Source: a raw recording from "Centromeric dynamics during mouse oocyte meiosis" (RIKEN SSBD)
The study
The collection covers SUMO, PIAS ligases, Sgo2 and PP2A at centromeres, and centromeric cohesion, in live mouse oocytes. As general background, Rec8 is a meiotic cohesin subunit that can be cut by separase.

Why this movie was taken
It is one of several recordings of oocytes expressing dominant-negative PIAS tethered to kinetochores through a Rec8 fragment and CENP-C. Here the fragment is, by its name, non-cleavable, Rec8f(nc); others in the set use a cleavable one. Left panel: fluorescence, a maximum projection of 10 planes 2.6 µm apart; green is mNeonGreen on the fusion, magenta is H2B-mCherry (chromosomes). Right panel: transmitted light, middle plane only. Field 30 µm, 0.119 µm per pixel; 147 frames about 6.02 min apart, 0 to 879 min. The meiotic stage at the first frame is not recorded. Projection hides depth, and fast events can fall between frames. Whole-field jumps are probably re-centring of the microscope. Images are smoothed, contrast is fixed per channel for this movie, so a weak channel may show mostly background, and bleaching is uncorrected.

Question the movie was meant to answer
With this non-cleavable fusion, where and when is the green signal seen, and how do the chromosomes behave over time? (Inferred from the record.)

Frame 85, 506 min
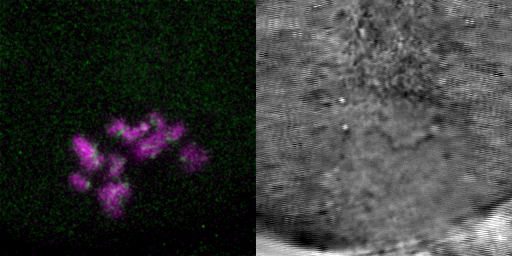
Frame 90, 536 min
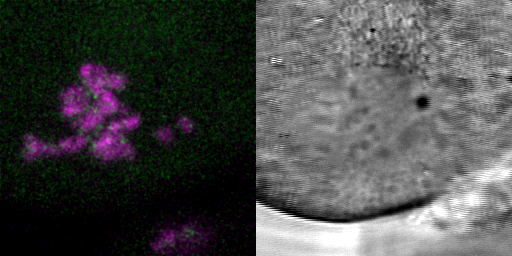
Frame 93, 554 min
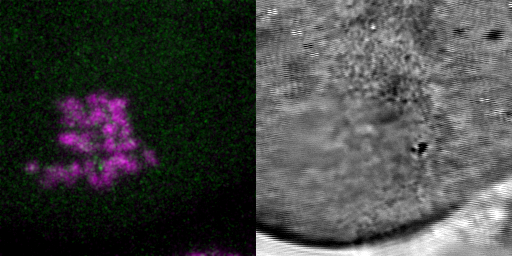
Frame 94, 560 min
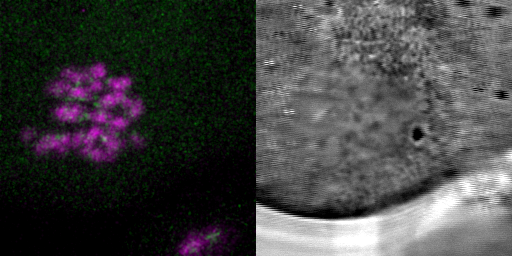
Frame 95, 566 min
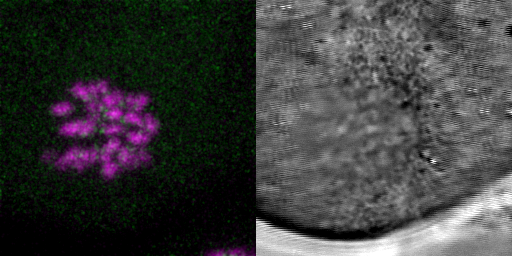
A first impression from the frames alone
Chromosomes keep leaving and rejoining the meiosis II group for over six hours. Seen: strays appear on changing sides and return repeatedly (about 536, 650, 692, 710-722, 777, 849 and 879 min), with rounder groups between (674, 831 min). Known: a mouse egg normally holds a stable metaphase II plate until fertilization. Inference: the spindle captures chromosomes but does not retain them, through unstable kinetochore attachment, early sister loss or unbalanced motor forces. A compact plate in one sister recording means the fusion alone may not explain it.

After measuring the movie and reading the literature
Small chromosome bodies wander from the egg's plate
In this mouse egg a few small chromosome bodies, about half of them too small to be whole chromosomes by a rough measure, repeatedly leave and rejoin the main group for hours, as is already described for eggs whose sister chromatids have come apart too early.

What could not be tested comes first: there is no z-stack, tubulin marker or uninjected control, and kinetochore dots on late strays are too dim to count. The nature of the strays is inferred, and the role of the fusion is untested.

The observation holds. After meiosis I the egg chromosomes spread and congress from about 500 min. From 578 to 879 min at least one body stands 1 um or more clear of the group in 40 of 51 frames, up to 6.6 um away; demanding 2 um leaves 22-28 of 51 depending on threshold. Strays appear on opposite sides, and two can be followed until they merge with the group. Projection cannot create such gaps, though it can fake a merger and change the apparent shape of the core. The six-hour span includes normal congression; the recurrent phase is about 4.6 hours.

Size separates the readings only in part. Against a mean dyad (one twentieth of projected H2B), 34 of 70 stray detections are below 0.45, 30 lie between 0.45 and 0.75, and 6 are larger. The first class is smaller than expected for most whole chromosomes; the second could be single chromatids of long chromosomes or small dyads. The same measure gives about 1.35 for a stray in oocyte L8, so it can register a dyad. But one apparent track rises from 0.30 to 0.76 in four frames, so sampling planes 2.6 um apart dims some bodies. Meanwhile most chromosomes stay in a core that slowly flattens. A few prematurely separated sisters shuttling on a mostly working spindle fit best, at about 0.65; poorly held intact dyads stay possible.

Repetition is uneven. In the last 25 frames strays are present in 20/25 here, 25/25 in cleavable L18, 4/24 in non-cleavable L8, 1/25 in non-cleavable L24 and 0/25 in cleavable L50. So the linker type does not predict it, and neither does expression of the fusion alone.

The probable source, Ding et al. 2018, was not available; PMC12436617 cites it for the need for PIAS and SUMO in keeping pericentromeric cohesin after anaphase I, which makes early sister separation the expected result. The nearest opened paper, PMC11442388, already reports single chromatids oscillating between poles at metaphase II in mouse oocytes, and PMC12618256 reports up to four scattering chromatids after REC8 loss. Nothing of substance is left as new: the finding is confirmed but ordinary.

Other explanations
(a) Intact, some small, dyads not retained because attachments are unstable: shown in its favour, 6/70 bodies >=0.75, 30/70 ambiguous, one clear dyad-sized stray in L8 (1.35). Against, 34/70 below 0.45 and the core keeps most chromosomes. 0.20 as main cause in this oocyte; a mixture is possible. (b) Slow congression or imaging/culture stress with no cohesion loss: explains early strays and L24, which settles; less well strays to the last frame in main and L18. Untested without uninjected controls. 0.10. (c) Pure projection effect of a stable plate: gaps up to 6.6 um exclude it for the separated bodies; it may explain round versus bar-shaped cores and some apparent 'returns'. 0.03. (d) Effect specific to the non-cleavable linker: came out against, cleavable L18 has strays in 25/25 late frames and non-cleavable L24 in 1/25. 0.02.

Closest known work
Nearest: PMC11442388 (opened). Sycp3-null mouse oocytes, live tracking: at metaphase II single chromatids 'either oscillated between the poles or remained stable within the metaphase plate'. Same stage and behaviour; differs in the origin of the chromatids and in proper 3D centromere tracking with identified chromatids. PMC12618256 (opened): REC8 degradation in mouse eggs gives up to four single chromatids and measured scattering; similar number (1-4 per frame here), different trigger. PMC12436617 (opened): cites Ding 2018 for PIAS/SUMO. PMC8629431 (opened): single chromatids after loss of centromeric REC8; background. PMC5454377 (abstract only): premature sister separation in aged eggs. Left as new: only that it can be seen over ~4.6 h in this construct.

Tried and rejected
Corrected from the first version: isolated bodies >=0.9 dyad are 4 of 78, not 'about 5'; core area is 70-99, not 83-99 um2; I had said the size fractions could only be over-estimates, but planes 2.6 um apart can also dim a body lying between them; L18 strays are now counted. Projection-only (rejected for separated bodies). Non-cleavable-specific effect (rejected). Counting kinetochore dots on strays (signal too weak; one of the 16 crops, L8 frame 161, was mis-centred). Pooled stray medians for other2, other4 and other5 in a check were inflated by prometaphase clusters and polar bodies and not used. A check failed (missing module), rerun as a check. In a check frames before 83 are meiosis I.

